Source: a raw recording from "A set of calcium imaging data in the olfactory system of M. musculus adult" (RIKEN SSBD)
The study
The authors use in vivo two-photon GCaMP imaging at several levels of the adult mouse olfactory system (sensory neuron cell bodies, their axon terminals in glomeruli, mitral/tufted cells) to compare activity during nasal airflow and during odors.

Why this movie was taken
It is one of a series of repeated trials at several airflow rates (50, 100, 200 and 300 among those listed) in the same field, anterior4. This is trial 3 at rate 50 (probably mL/min). It shows mitral/tufted cell dendrites in glomeruli; the GCaMP variant is not recorded. Left: fluorescence in gray, fixed contrast. Right: the same field as dF/F against the mean of 0-9 s; black no change, red, yellow, white increasing rises (+30, +80, +150%), blue and cyan falls (-25, -50%). Field 509 x 509 µm. 104 frames, 0.429 s apart, 0.0 to 44.2 s, each a 3-frame running mean. Stimulus times are not recorded; an onset near 13 s is only inferred from sampled trials of the series, and the offset is unknown. No motion or bleaching correction; single sniffs are not resolved, and fast flicker or banding may be aliasing.

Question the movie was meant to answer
Does calcium in mitral/tufted cell dendrites change during nasal airflow at this rate and, if so, where, when and in which direction?

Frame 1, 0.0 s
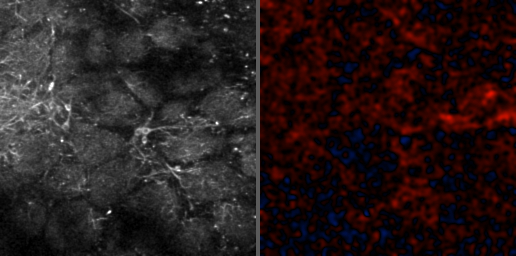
Mitral and tufted cells are the olfactory bulb's output neurons. Each mitral cell and most tufted cells send an apical dendrite into one glomerulus, where it branches into a tuft (PMC7485133). Sensory axons sharing a receptor type converge there and release glutamate, depolarizing the tuft and letting calcium in, which GCaMP reports. Periglomerular and short-axon cells, largely unlabelled here, restrain both the axon terminals and the tufts, so a glomerulus can be driven up or pushed below its resting level. Other work reports that sensory neurons in the rodent nose also respond to mechanical force (PMC12506969), so airflow alone may engage this circuit; the trial tests that at a low rate.

The tufts form rounded, textured patches of neuropil, roughly 70-100 µm across, separated by darker gaps. Near the center, two touching cell bodies with dark nuclei lie between glomeruli and extend processes into their surroundings, probably a pair of superficial tufted cells. A smaller body sits about 20 µm below them.

The network shows no organized activity yet. Most of the field lies a few percent above its baseline mean, but other trials in this field begin with the same brief excess, so it is probably the recording settling. A stronger elevation, about 10%, runs along dendrites and glomerular borders beside the pair; spontaneous or breathing-linked activity could add it, although slight tissue movement could mimic it along such sharp edges. Nothing yet indicates an airflow response.

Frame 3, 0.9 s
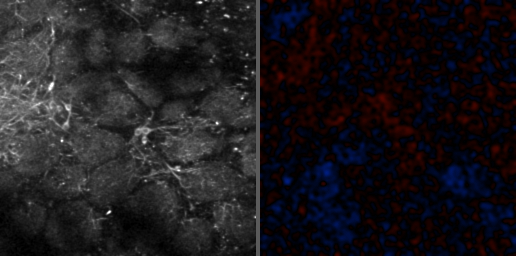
The resting network is drifting rather than responding. The elevation along the dendrites and glomerular borders beside the presumed tufted pair falls from about 10% to 2% within 0.9 s, along with the weaker excess across much of the field. The field-wide part also fades at the start of other trials in this field, so it is probably the recording settling. Calcium clearance after a brief spontaneous input could explain the stronger local part, but so could tissue movement along those edges.

Small decreases meanwhile become more coherent in a few tufts: one glomerulus beyond the crossing dendrites below that pair, and a group on the opposite side of it. The deficit fills neuropil patches about the size of a glomerulus, which suggests that dendrites sharing one glomerulus fluctuate together, probably through common sensory input and dendritic coupling. Because baseline is the 0-9 s mean, being low now does not require active inhibition; these tufts may simply be more active later in that window. Nothing here points to airflow.

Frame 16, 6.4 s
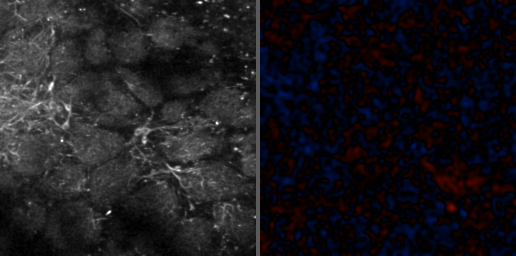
Spontaneous activity is moving between glomeruli, each on its own schedule. The tuft beyond the crossing dendrites, about 5% low at 0.9 s, stays low until about 3 s, returns to baseline by 3.9 s, then climbs weakly above it by 6.4 s. This supports the reading that its early deficit meant low activity relative to later, without requiring inhibition. The rise fills much of that glomerulus and reaches along a bright process at its edge, consistent with calcium entering a tuft and its parent dendrite. A neighbor beside the presumed tufted pair rises by about 5% near 4.5 s and has largely subsided a second later. The small body beneath the pair brightens alone by about 15% near 3.4-3.9 s, so it too keeps its own timing.

Such separate timing suggests local drive, probably fluctuating sensory input or intrinsic bursting: external tufted cells burst rhythmically without input (PMC7485133). Slight tissue movement remains possible, especially for the small paired rise and fall below the active tuft. With changes this small and before the inferred onset, airflow is an unlikely cause.

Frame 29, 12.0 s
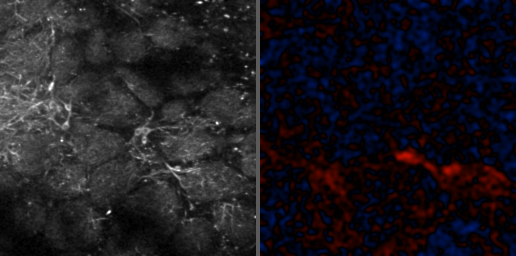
The spontaneous activity now lasts longer and draws in more cells. The tuft beyond the crossing dendrites stays above its resting mean for the whole interval, nearly six seconds, then strengthens along its entry and spreads toward its far side. Such persistence suggests repeated bursts or sustained drive rather than one brief input. A glomerulus on the opposite side of the presumed tufted pair joins by 9.4 s and weakens by 12.0 s, while a dim tuft above the pair rises only between about 9.4 and 10.3 s.

By 11.2 s, calcium also rises in processes below the pair and along a strand continuous with the active tuft, reaching about 23% there by 11.6-12.0 s. This suggests a dendrite linking the two, but a lag of seconds is too long for electrical spread, so later firing or separate input is likelier. The small body beneath the pair falls to about 20% below its mean near 10.3 s and is still low at 12.0 s, while the pair itself stays near rest. Reduced resting firing of that one cell would explain this; a focus shift is possible, but sideways movement is negligible.

All this began without a shared onset and before the inferred airflow, so it is probably ongoing activity.

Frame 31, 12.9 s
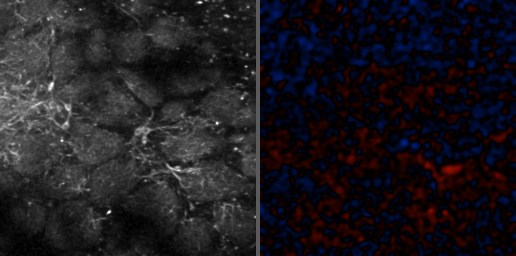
The spontaneous episode is ending, as mitral and tufted dendrites clear calcium faster than it enters. The processes below the presumed tufted pair fade most, from about 23% above rest at 12.0 s to 7% at 12.9 s. The tuft beyond the crossing dendrites holds until 12.4 s, then weakens across its neuropil, and the glomerulus on the opposite side also subsides. Pumps and exchangers probably remove the calcium once firing slows, with indicator kinetics and the running mean stretching the decline.

Bright dendritic branches at the tuft's near edge stay elevated. Thicker dendrites clear calcium slowly because they have less membrane per volume, though continued local input would look the same.

The small body beneath the pair stays about 10% low while the processes near it brighten and fade, so the two are not a simple displacement pair. A faint, diffuse rise in glomeruli above the pair is too weak to call an airflow response.

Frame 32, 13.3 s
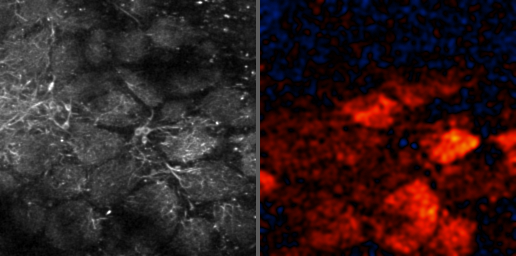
Many glomeruli switch on together, the first shared onset of the trial. Calcium rises strongly in the tufts beside and below the presumed tufted pair, moderately in one on its upper side, and in others toward the field's lower and lateral edges. The rise fills each neuropil patch and stops near its border, so movement is an unlikely cause.

Such synchrony points to common sensory drive: axons probably release glutamate onto many tufts at once, opening receptor channels and voltage-gated calcium channels. All the other trials of this field that were compared, at rates 50, 200 and 300, begin in this same frame, so a timed stimulus fits far better than a chance inhalation. Mechanical activation of sensory neurons could provide the drive; odor traces or sniffing triggered by the stimulus could too, since sniffing alone can raise bulb calcium in clean air (PMC3610170).

The absence of response in the upper glomeruli probably reflects scan order, because the response grows from upper to lower scan lines in every trial. Some selectivity is real: the tuft beyond the crossing dendrites barely changes although brightening neighbors lie on the same lines. The pair of cell bodies rises only about 10% so far, and the small body beneath it not at all.

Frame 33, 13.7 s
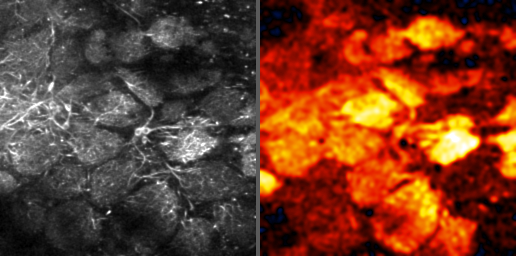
The shared activation spreads through most of the field while staying graded. Calcium averages about 130% above rest in the tuft beside the presumed tufted pair, with its core at the display limit, about 110% in a small lateral tuft and 95% in the pair's upper neighbor. The glomeruli among the dense dendrites rise by about half, and the upper glomeruli, flat at 13.3 s, by up to about 70%. Line-by-line scanning explains most of the upper glomeruli's apparent lag, since they were sampled before the input arrived. The dense-dendrite group nevertheless starts later than tufts on the same scan lines, so some latency differences are probably real.

The fast, widespread rise suggests many sensory axon types releasing glutamate together, probably amplified by tuft spikes and coupling within each glomerulus. The different amplitudes could reflect receptor-specific sensitivity to flow or odor traces, or local inhibition. The presumed tufted pair and its processes brighten too, so both cells probably fire with their neighbors, whereas the small body just beneath them hardly changes.

The tuft beyond the crossing dendrites, active before onset, rises only about 10%, so earlier spontaneous activity does not predict this response. Lower lateral tufts are equally weak.

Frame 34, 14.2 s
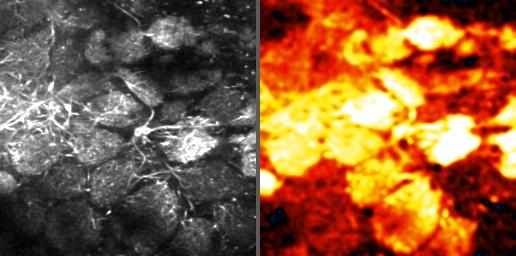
Calcium is still building in the driven tufts, which separate further from the weak ones. The tuft beside the presumed tufted pair, its upper neighbor and an upper glomerulus now reach or exceed the 150% display limit, hiding their peaks. The glomeruli among the dense dendrites climb strongly too. Continued firing and glutamate release probably let calcium enter faster than pumps remove it, although the three-frame mean would also turn one abrupt onset into a ramp this long.

The pair's cell bodies and processes now brighten sharply to about the display limit, including the process leading up to an elongated, strongly active tuft and the one entering the tuft beside them. Calcium throughout both cells suggests spikes invading their dendrites, beyond local synaptic entry.

The tuft beyond the crossing dendrites and several lower lateral tufts remain only weakly raised beside strong responders, and out-of-focus neuropil may supply part of even that. This spread favors receptor-specific input or local inhibition over uniform arousal.

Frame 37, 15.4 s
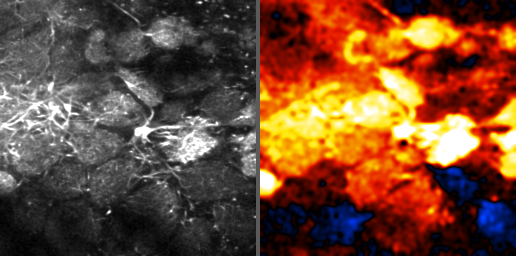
The response now splits into three kinds of tuft: sustained, transient and suppressed. Calcium peaks around 14.6 s among the dense dendrites and in many other tufts. By 15.4 s it has clearly fallen there, in the upper glomeruli and most steeply below the presumed tufted pair, where it drops by more than half, so extrusion now outpaces entry as sensory drive adapts or inhibition builds. The tuft beside the pair and the two cell bodies stay at the display limit, hiding any change there, but the pair's unclipped processes have begun to decline: the one toward the elongated tuft by about a third, the one entering the neighboring tuft less.

The lower lateral tuft falls below rest from about 15.0 s, reaching 15-20% below it by 15.4 s, and the near edge of the tuft beyond the crossing dendrites dips as well. Lower tufts on the opposite side join. Other work shows that periglomerular and short-axon cells inhibit output neurons directly (PMC6565375), and short-axon cells link glomeruli, so active glomeruli probably suppress these cells' resting firing. Loss of earlier spontaneous activity may contribute, because it raised the first tuft's baseline. The deficits fill glomerulus-shaped patches, arguing against sideways movement, but a focus shift remains possible.

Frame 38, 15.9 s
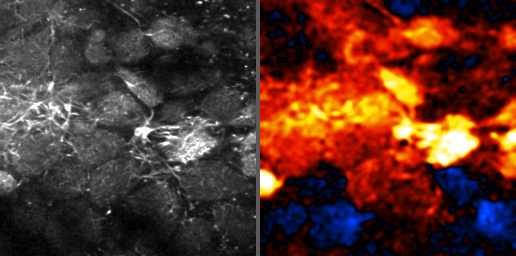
Excitation is now ending in most driven tufts, while a few hold it. Within 0.4 s, calcium falls steeply in the upper glomeruli and the tufts among and below the dense dendrites, so firing has probably dropped and extrusion dominates. The elongated tuft above the presumed tufted pair declines more slowly.

The tuft beside the pair also begins to fall: its margins drop below the display limit while its core stays there. Of the two cell bodies, the one nearer that tuft stays close to its ceiling while the other eases, a first hint that they follow different inputs. A small tuft at the lateral edge below the dense dendrites remains at the limit, so prolonged drive is not unique to one glomerulus.

Suppression meanwhile spreads to a tuft below the dense dendrites that was near rest at 15.4 s, and the lower lateral deficits persist. Lateral inhibition probably outlasts the excitation here, although fading out-of-focus fluorescence from active neighbors could also uncover an earlier deficit.

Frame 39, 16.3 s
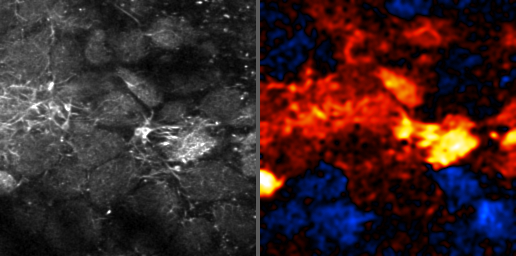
Calcium clearance now dominates throughout the driven network, and suppression is reaching more glomeruli. Calcium among the dense dendrites roughly halves in 0.4 s, leaving individual processes raised above the fading neuropil, while the tufts just below return nearly to rest. Thicker dendrites may clear more slowly, as they seemed to at 12.9 s, or their cells may still be firing.

The tuft beside the presumed tufted pair drops to about 105% above rest, and the cell body nearer it stays slightly higher. The other body falls faster, by about 40% of its rise, in step with the elongated tuft. The two cells therefore probably serve these two glomeruli separately. The small lateral tuft below the dense dendrites stays near the limit, so decay is not uniform.

A glomerulus above the dense dendrites, near rest at 15.9 s, now dips below it, and the deficits in the lower tufts fill in. Inhibition outlasting excitation would explain this, but so would lost resting drive or fading out-of-focus light. In trials at 200 and 300 in this field, driven tufts stay raised until about 23.6 s; if airflow lasted as long here, the cells have adapted rather than lost the stimulus.

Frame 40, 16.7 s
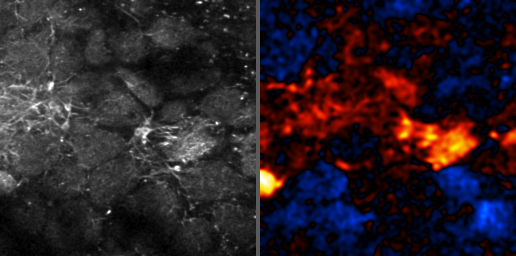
Excitation keeps draining from the neuropil while two compact sites light up. Calcium among the dense dendrites falls close to rest within 0.4 s, but individual processes there stay raised, fitting slow clearance from thick dendrites or firing confined to some cells. The elongated tuft and the farther body of the presumed tufted pair drop together, and the tuft beside the pair declines with the nearer body. The small lateral tuft barely changes, so its drive probably continues.

A compact structure at that tuft's lower edge, silent at the burst's peak, has climbed to about 45% above rest, and a slender process below the dense dendrites rises again to about 30%. Their delay suggests juxtaglomerular cells recruited by the active network, or freed as inhibition relaxes, rather than driven directly by the sensory volley.

Glomeruli between the dense dendrites and the pair dip marginally below rest, as do patches among the upper glomeruli. Firing there may pause through feedback inhibition or afterhyperpolarization, though bleaching or a focus shift could add a shallow, broad loss. The established lower deficits hardly deepen as their neighbors dim, which weakens the idea that out-of-focus light was hiding them.

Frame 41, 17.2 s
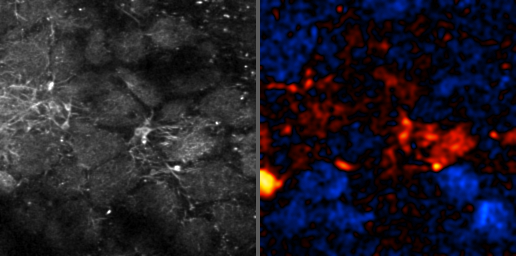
The driven network is returning to rest, and the tuft beside the presumed tufted pair shares in the fast decline. Its rise more than halves within 0.4 s, from about 57% to 25%, so its firing has probably dropped sharply. The nearer cell body falls almost as fast, to about 40%, and the farther one to about 15%, so both cells still decline broadly with their tufts; a thick soma could clear slightly later.

Activity is shifting to other cells. The small body beneath the pair climbs to about 20%, and a thin curved process below it brightens slightly with it. The compact structure at the tuft's lower edge reaches about 65% and the slender process about 40% as their neighbors dim. Local firing is probably starting in a few juxtaglomerular cells, though a small focus shift could brighten such sharp features.

The small lateral tuft has begun to fall, to about 105%, later than any other driven tuft. Shallow undershoot spreads through glomeruli above the fading tuft and near the dense dendrites, while the lower deficits hold steady. Inhibition or reduced resting drive fits; bleaching may contribute.

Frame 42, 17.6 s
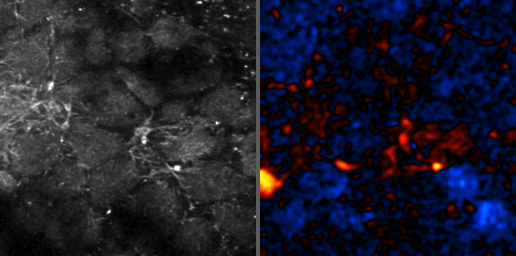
Calcium clearance nearly finishes in the main driven tufts, leaving activity confined to a few cells and processes. The tuft beside the presumed tufted pair falls to about 10% above rest and the elongated tuft is back at baseline; the nearer body of the pair follows at about 18% and the farther one is at rest.

The small body just beneath the pair instead rises past 30%, together with the thin curved process below it, so a third cell is probably firing after its neighbors have stopped. The compact structure at the tuft's lower edge reaches its peak, about 75%, while the neuropil around it drains. Dendrites converge on it, so it is probably another tufted or periglomerular cell body firing on its own schedule. A focus shift could also brighten such structures, and a faint new thread-like rise among the upper glomeruli hints at slight movement, although sideways shift is under half a micrometre. The small lateral tuft falls to about 90%.

Suppression also diverges: the lower tuft on the opposite side returns almost to rest, whereas the tuft below the slender process, the one beyond the crossing dendrites and the lower lateral one stay low. That unevenness argues against bleaching as the main cause.

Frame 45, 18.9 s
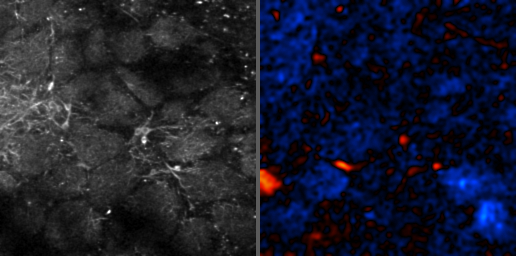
The shared excitation has now left the neuropil, and calcium stays raised only in a few compact cells and processes. The tuft beside the presumed tufted pair and the pair itself reach rest by about 18.5 s, so they end their response together. The small body beneath the pair stays 25-35% raised, dipping slightly at 18.9 s, which continued firing of a separate cell would produce. The compact structure at the tuft's lower edge now dims to about 25%. The small lateral tuft drains over the interval, from roughly 90% to 50% above rest.

The slender process between glomeruli below the dense dendrites hardly changes, at about 45%. Such persistence suggests a separately firing juxtaglomerular cell. A slight focus shift across this border could mimic it, but similar late activity appears there in other trials at this rate, which favors a real delayed response.

Suppression outlasts excitation in the tuft beyond the crossing dendrites, where it deepens, in the lower lateral one and in the tuft beneath the slender process. Sustained inhibition or lost resting drive fits. The lower tuft, already recovered, now rises faintly above rest, perhaps as spontaneous activity resumes.

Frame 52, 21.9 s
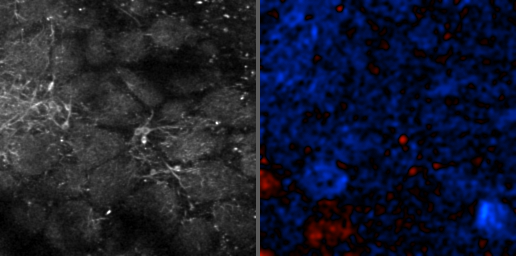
The network is moving from recovery after the shared burst back to cells and glomeruli acting separately. The small body beneath the presumed tufted pair climbs to about 50% above rest near 20.2-20.6 s, then falls by 21.9 s, and the thin curved process below it brightens with it. The pair itself and the neighboring tuft stay at rest, so this is probably a third cell firing alone. A focus shift is less likely, because body and process change together while adjoining structures do not.

The lower tuft's faint rise becomes a coherent, glomerulus-wide elevation of about 6% by 21.0 s and persists, probably a new spontaneous episode or delayed release from inhibition. The small lateral tuft and slender process keep draining, the latter to near rest.

Suppression lifts unevenly. The tuft beyond the crossing dendrites recovers about half of its deficit, while the lower lateral one stays nearly 20% low and the tuft below the slender process recovers little. Local inhibition or lost resting drive must therefore last differently in each. The shallow, broad deficit elsewhere could include bleaching.

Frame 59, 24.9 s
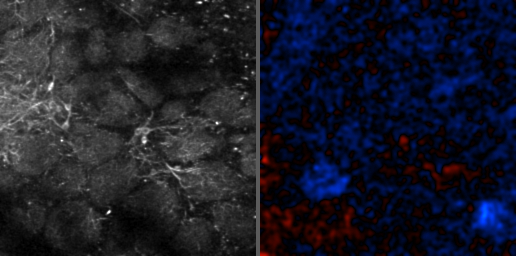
The network is rebounding from undershoot while spontaneous activity reappears in separate places. The upper glomeruli and those around the dense dendrites start back toward rest from about 23.6-24 s. Bleaching would not reverse. Other trials at this rate also begin to lift near this time, and at rates 200 and 300 the sustained excitation collapses at about 24 s. The airflow therefore probably ends here, and the shallow deficit was partly inhibition or lost drive maintained while air flowed, although a slow focus change remains possible.

The lower tuft's elevation weakens by 23.2 s; a fainter rise then spreads into its lateral neighbor, which had been below rest. Calcium also rises beside the small lateral tuft. From 24.0 s, dendrites along the near edge of the tuft beyond the crossing dendrites rise again, as before the burst, which suggests that its earlier drive is resuming. These weak, separate rises resemble spontaneous activity more than a second shared response.

The lower lateral tuft and the one below the slender process stay low, so suppression there is independently prolonged. The small body beneath the presumed tufted pair rises modestly once more near 24 s, to about 25%, then fades; a small deficit beside it near 23 s makes movement a possible contributor.

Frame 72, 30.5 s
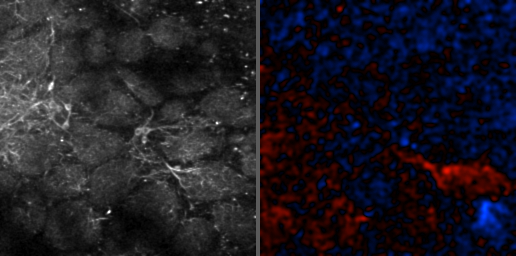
The network is back in locally paced activity, and the tuft beyond the crossing dendrites now leads it. After being suppressed by the burst, this tuft climbs from a rise along its near edge at 24.9 s to one filling its neuropil by 28.8 s, and stays high. Calcium also rises along the strand toward the presumed tufted pair, much as at 12.0 s. Its own drive has probably resumed, perhaps with rebound after inhibition.

Suppression of the tuft below the slender process persists to 25.7 s, then lifts within about a second, soon after the probable end of airflow, suggesting that inhibition ends or resting firing returns abruptly. The lower lateral tuft recovers only slowly, from about 16% to 11% below rest, so it is controlled separately.

The small body beneath the pair drops below rest from about 26 s, by nearly 20% at 27.9 s, as it did at 10.3 s, while the pair itself stays near baseline. Sideways movement is too small to explain this, so reduced firing of that cell or a focus shift is likelier. A weak, broad rise spreads through the dense-dendrite side while the opposite upper side stays low; slow tissue tilt could contribute.

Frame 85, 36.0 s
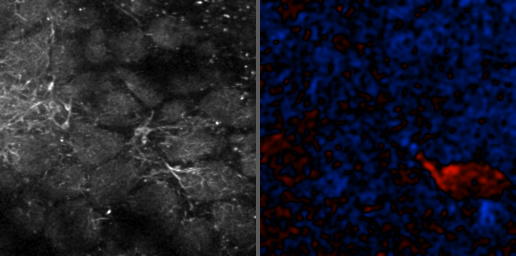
One glomerulus now holds steady activity while its neighbors fire in brief, separate episodes. The tuft beyond the crossing dendrites stays active throughout, slackening slightly around 31-33 s and ending evenly filled and sharply bounded, so its sensory input or coupled bursting probably keeps replacing the calcium being removed. The strand toward the presumed tufted pair reaches furthest at 34.3 s, then shortens, so calcium there varies while the tuft holds.

The lower lateral tuft continues its slow recovery, its deficit shrinking from about 11% to 7% but still clear at its core, as inhibition fades or resting firing returns. Its gradual return contrasts with the abrupt lift of the tuft below the slender process.

Below the dense dendrites, a compact structure lights up by 32.2 s, peaks above 50% near 34.3 s and is almost dark by 36.0 s, probably one juxtaglomerular cell firing.

The broad rise on the dense-dendrite side mostly vanishes within two seconds and partly returns at 35.2 s, too fast for slow tilt alone. The shallow upper deficit persists, and bleaching or focus could contribute.

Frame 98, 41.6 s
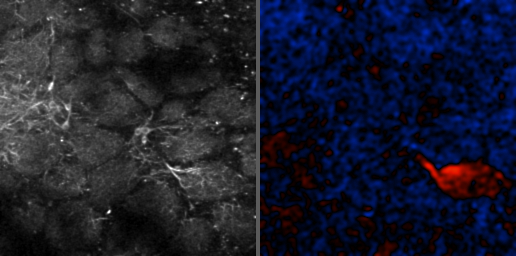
The tuft beyond the crossing dendrites keeps its activity going in slow waves. Its calcium slackens at 36.9 s, mostly in the far neuropil, then builds through 39.9-40.8 s to its highest since the burst, a little over 40% above rest in branches near its entry, and eases by 41.6 s. This suggests repeated bursts or varying sensory drive, with stronger local entry or slower clearance in the thick proximal branches. The strand toward the presumed tufted pair reaches furthest at 39.0-39.5 s, just before the tuft peaks, then shortens, so it does not simply follow the tuft.

The lower lateral deficit below this tuft remains clear until about 37.8 s and then shrinks unevenly, to a few percent by 41.6 s. It eases while the active tuft strengthens, the opposite of what suppression driven by that neighbor predicts; independently fading inhibition or returning resting drive fits better.

No second shared onset appears. The shallow deficit broadens through the upper field, probably including bleaching or focus drift.

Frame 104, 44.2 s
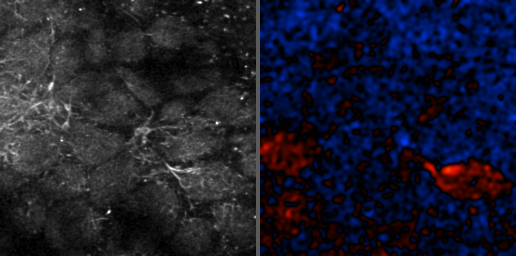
The network ends the trial in locally paced activity. The tuft beyond the crossing dendrites eases across its neuropil until about 43.3 s, while branches near its entry stay high and brighten slightly at 44.2 s, so input or bursting there probably continues. A small tuft above the presumed tufted pair rises weakly, by about 5%, at 42.1 s and stays slightly raised, as it had briefly near 32 and 39 s. A lateral glomerulus below the dense dendrites then climbs from 43.3 s to fill its patch, and a lower one rises again. Their late overlap could reflect shared drive, but most of the field does not join.

The small body beneath the pair sinks to about 20% below rest while the pair itself stays within several percent of it. Reduced firing of that one cell is plausible, though a focus shift remains possible.

Overall, one brief, graded activation near 13.3 s, with selective suppression following, fits an airflow response at this rate. Other trials in this field start in the same frame with nearly the same early pattern, so a timed stimulus rather than chance activity caused it. Without an odor-free control or recorded sniffing, flow itself cannot be separated from odor traces or stimulus-evoked sniffs.

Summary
Mitral and tufted cells receive glutamate from sensory axons in glomeruli, where local interneurons restrain them; GCaMP reports the resulting dendritic calcium. Until about 12.9 s, glomeruli fluctuated separately, most persistently the tuft beyond the crossing dendrites. Near 13.3 s many tufts rose together, probably through shared sensory drive. Calcium peaked around 14.6 s in many, some beyond the 150% display limit. The tuft beside the presumed tufted pair held its rise longer, reaching rest near 18.5 s; a few small juxtaglomerular bodies and processes lit up late, between about 15.4 and 20.6 s. From about 15 s other tufts fell below rest, the lower lateral one by nearly 20%, more at its core, consistent with lateral inhibition or lost resting drive. A shallow, broad deficit began to lift near 24 s. Recovery was uneven: the tuft below the slender process recovered abruptly soon after 25.7 s, the lower lateral one gradually until about 42 s. From 24.0 s the tuft beyond the crossing dendrites became active again and stayed so to the end. A shallow late deficit may include bleaching or focus drift.

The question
Yes, dendritic calcium changes in both directions, and the change is time-locked. By 13.7-14.2 s it rises in most glomeruli, from about 10% to beyond 150%; the later start of the upper ones is mostly scan order. At 16.3 s driven and suppressed tufts lie side by side, and at 21.9 s excitation has mostly gone while the lower lateral deficit remains. Glomerulus-shaped changes of opposite sign, with sideways shifts under half a micrometre, argue against movement. The three other rate-50 trials start in the same frame with almost the same early map, as do one trial each at 200 and 300, so chance activity is excluded in practice. Odor traces or sniffing evoked by the stimulus remain possible. At 200 and 300 strong tufts stay raised until a collapse near 24 s, whereas at 50 excitation is over by about 18 s. If airflow lasted equally long, low flow gives a transient response and higher flow a sustained one; one trial per higher rate cannot establish the relation.

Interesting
1. *Small cells fire after the tufts stop.* A compact structure at the edge of the tuft beside the pair peaks at 17.6 s, a slender process stays raised from about 16.7 to 20 s, and a small body beneath the pair peaks near 20.2 s while the pair is at rest. Late activity of the first two recurs in the other rate-50 trials, so confidence that it follows the stimulus is fairly high; the small body's timing varies. Delayed recruitment or release from inhibition could cause it. Cell-type labels and GABA receptor block would test this.

2. *The burst interrupts an ongoing active tuft.* The tuft beyond the crossing dendrites is active at 12.0 s, suppressed after about 15 s and active through 44.2 s. In trial 1 it stayed low to the end and in trial 2 it barely fell, so its resting state probably sets the outcome. Confidence is moderate that activity was interrupted here, low that the burst caused its return. Sham trials and paired recording of axon terminals would separate intrinsic from sensory drive.

3. *Two touching tufted cells follow different tufts.* As the burst ends, the body nearer the adjoining tuft declines with that tuft, while its partner falls sooner, in step with the elongated tuft; the same order appears in all four rate-50 trials. This fits one glomerulus per cell. Confidence is moderate because both bodies saturate at the peak; dendrite tracing would test it.

